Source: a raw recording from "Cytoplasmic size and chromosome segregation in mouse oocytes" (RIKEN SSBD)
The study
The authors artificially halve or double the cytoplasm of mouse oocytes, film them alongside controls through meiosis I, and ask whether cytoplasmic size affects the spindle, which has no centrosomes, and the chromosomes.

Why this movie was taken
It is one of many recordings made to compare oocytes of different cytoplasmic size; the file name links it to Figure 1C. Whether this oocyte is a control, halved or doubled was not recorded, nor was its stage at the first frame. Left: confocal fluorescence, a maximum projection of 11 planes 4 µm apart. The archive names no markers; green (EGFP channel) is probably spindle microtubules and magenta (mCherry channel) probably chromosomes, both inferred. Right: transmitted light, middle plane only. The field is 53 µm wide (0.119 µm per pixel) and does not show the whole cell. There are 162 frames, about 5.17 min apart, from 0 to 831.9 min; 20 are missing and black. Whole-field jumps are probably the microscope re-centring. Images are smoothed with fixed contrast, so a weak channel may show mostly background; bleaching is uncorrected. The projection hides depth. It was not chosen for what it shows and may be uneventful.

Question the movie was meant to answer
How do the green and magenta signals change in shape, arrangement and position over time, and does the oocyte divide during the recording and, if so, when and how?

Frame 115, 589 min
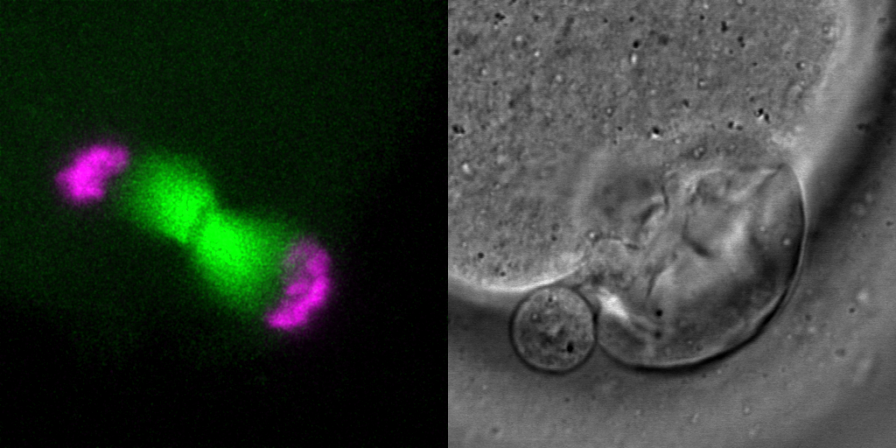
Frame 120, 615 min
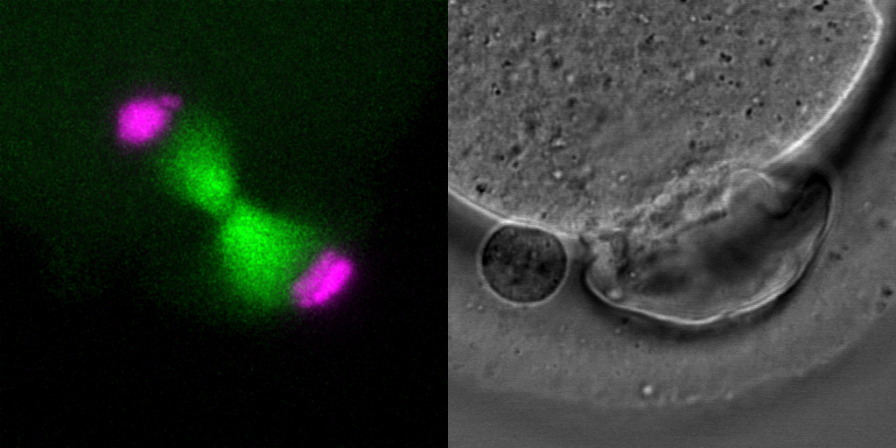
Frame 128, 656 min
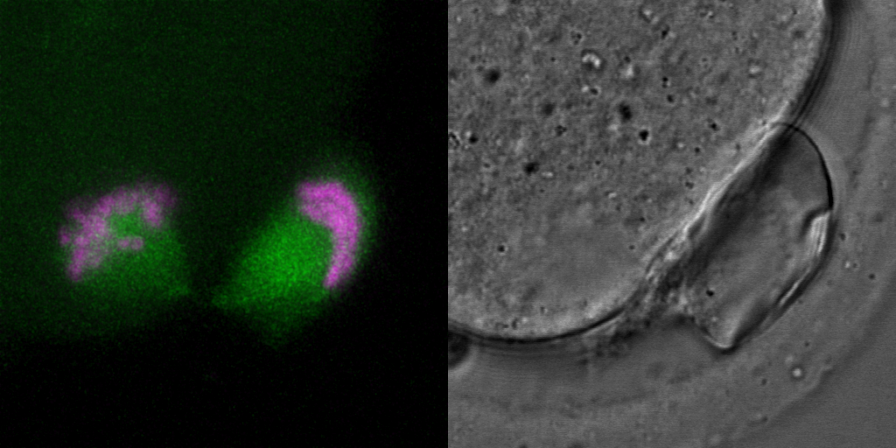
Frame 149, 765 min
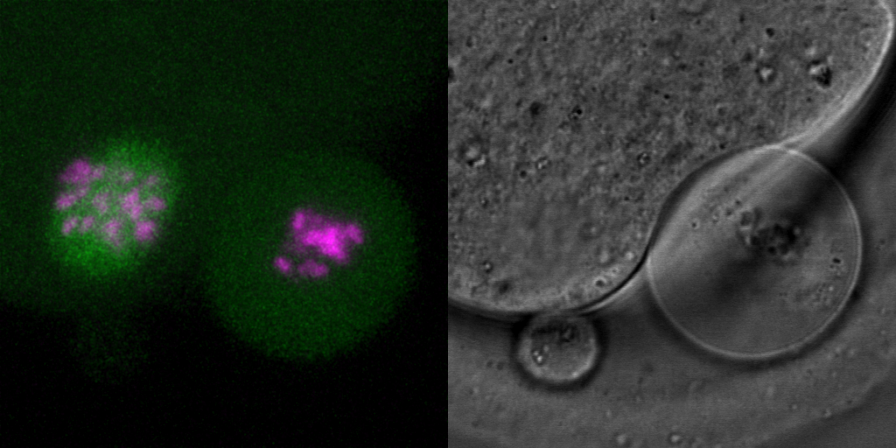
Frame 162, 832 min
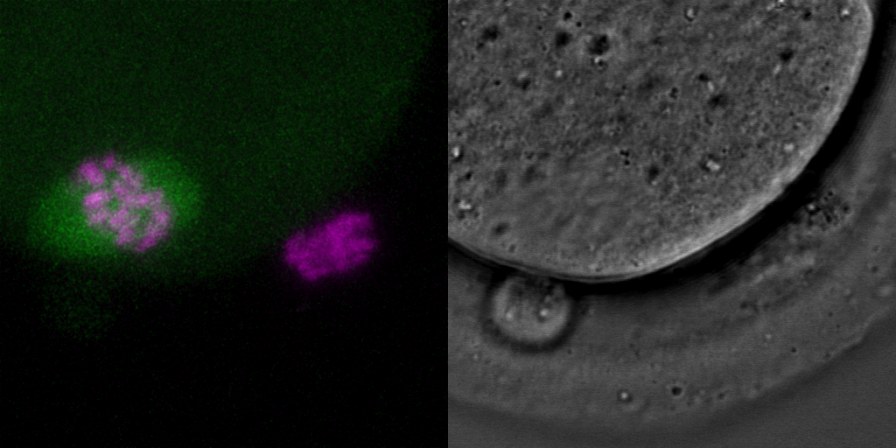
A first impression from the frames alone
The polar body rounds up and loses its microtubule array in one frame interval, then bursts about half an hour later while the oocyte is unharmed. Frames: the flattened cell of 713 min is a sphere about 23 µm across at 734 min, with even, weaker marker and clumped chromosomes. The notes place the change between 729 and 734 min. It is intact at 765 min, and by 780 min only debris and a bare chromosome clump remain. Established: microtubules can be disassembled by calcium influx or energy failure, and failure of ion pumps leads to swelling and lysis. Inference: because the shape change and microtubule loss coincide, one trigger such as ion entry or energy failure may cause both, with the membrane staying sealed to protein until the later burst. The two-step order differs from slow fragmentation.

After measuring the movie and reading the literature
A dying polar body swells, then bursts
In one of three mouse polar bodies filmed, the small cell cast off by the egg lost its spindle and became round within about five minutes, swelled for half an hour with no measurable loss of its fluorescent marker, and then burst, while the egg beside it looked unharmed; the cause is unknown.

What could not be tested comes first. The cause is unknown: there is no calcium, ATP or membrane dye and the light dose was not varied. The polar body's volume before rounding cannot be measured. This is one event, in one of three polar bodies; the other two did not lyse while in view, although one is often at the frame edge.

The first polar body dies a lytic death. At 729 min it is flattened and holds a microtubule array; one frame later it is a sphere and the array is gone. Peak green halves, a one-frame ratio of 0.50, while the oocyte spindle is unchanged; the worst step in a control polar body is 0.81.

The sphere then grows until 765 min. Green fits give 22.2 to 25.3 um and transmitted-light edges grow by a similar 14-16%, with scatter, so volume rises by about half. One automatic transmitted-light fit showed no growth and was rejected for shifted centres. Green concentration falls as volume rises: their product changes by +4%, or from -7% to +17% under other assumptions about gamma, black level and projection bias. A large leak is excluded, a small one is not. Between 765 and 775 min the cell bursts: green at the site is near background and a bare chromosome clump remains.

Could the image processing have produced this? The maximum projection hides depth, so it blocks the volume comparison at rounding and may explain a fall in summed green just before it. It cannot produce the loss of the array, the later growth seen also in single-plane transmitted light, or the burst. Missing frames widen the timing of the burst only.

I withdraw one point of my first version. Slow spindle dimming and chromosome clumping before rounding do not survive the control: the polar body's own peak fluctuates, and chromosome area in a healthy polar body varies by more. The first reader's single trigger therefore remains possible, about even odds, but coincidence within one frame is its only support. Light damage may contribute.

The abstract of the source does not mention this; the paper was not reachable. The nearest result I opened is pyroptosis in macrophages, which swell by up to 50% before sudden rupture. Degeneration of first polar bodies is known. What is left as new is a timed sequence in a single polar body: a familiar death in a less familiar cell, of modest interest.

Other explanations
1. Membrane already grossly leaky at rounding: against, marker retained. 0.05; a small leak below about 10% remains possible.
2. First step is rounding without swelling, with swelling only afterwards: not excluded because the third axis is hidden. 0.25. A mere turn of a disc is excluded by array loss and later growth; below 0.03.
3. Ordinary spindle disassembly followed by unrelated lysis: against, halving in one frame together with the shape change, and no such step in the control. 0.1.
4. Phototoxicity: 2 of 3 polar bodies, this oocyte and the anucleate fragment survive imaging, but a small cell may be more sensitive; dose was not varied. 0.4 as a contributor.
5. Medium osmolarity or damage from manipulation: a medium change should affect neighbours, none seen; handling of this oocyte is not recorded. 0.1.
6. Splice, focus or contrast artefact: oocyte spindle, cytoplasm and fragment continue across 142-143 and 149-151. Below 0.02.

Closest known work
NEAREST: PMC6294780 (opened). Pyroptotic macrophages swell gradually by up to 50% from about 13 min before sudden rupture, with ion entry before protein passage. Same: order, size of swelling, sudden rupture. Differs: cell type, known trigger, dyes and many cells; no meiotic spindle.
PMC10657445 (opened): swelling activates NINJ1 in several necrotic deaths. Same: swelling before membrane failure. Differs: fibroblasts, mechanism tested.
PMC4440248 (opened): review, postovulatory ageing triggers degeneration of the first polar body. Same cell, same end. Differs: no swelling time course in the passages read; ageing eggs.
PMC10654508 (opened): passages read do not describe polar body lysis.
PMC5142779 (opened): passages read were irrelevant.
PMC3513597 and PMC3179692 (abstracts only): oncosis as sodium influx and swelling; polar bodies 'designed for apoptosis'.
Left as new: only the timed sequence in one polar body. Strain-dependent early degeneration of mouse polar bodies is recalled from memory, not found here.

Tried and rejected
Prelude before rounding (spindle dimming, chromosome clumping): withdrawn after the control and the absolute trace. Summed projected green as total marker: a maximum projection does not sum depth. Fixed-threshold outlines merged with the oocyte in 144, 148, 149, and an automatic transmitted-light circle fit gave 27.3, 26.1, 26.4, 28.1, 26.7 um, with no growth, because centres shifted and it locked on other rings; replaced by fixed-centre edges. Control diameter in 3_19_L33 scatters (mostly 28-36 um, median 29.8 in the first ten and 32.0 in the last ten) and its frames with the polar body partly out of view are bad fits, so it is not used as a no-swelling control. Red outside chromosomes fell with volume (1.93 -> 1.37), but may be blur from chromosomes, so it is weak support. Searches 15, 19-21, 23, 25, 26, 31 found no time course of polar body swelling.

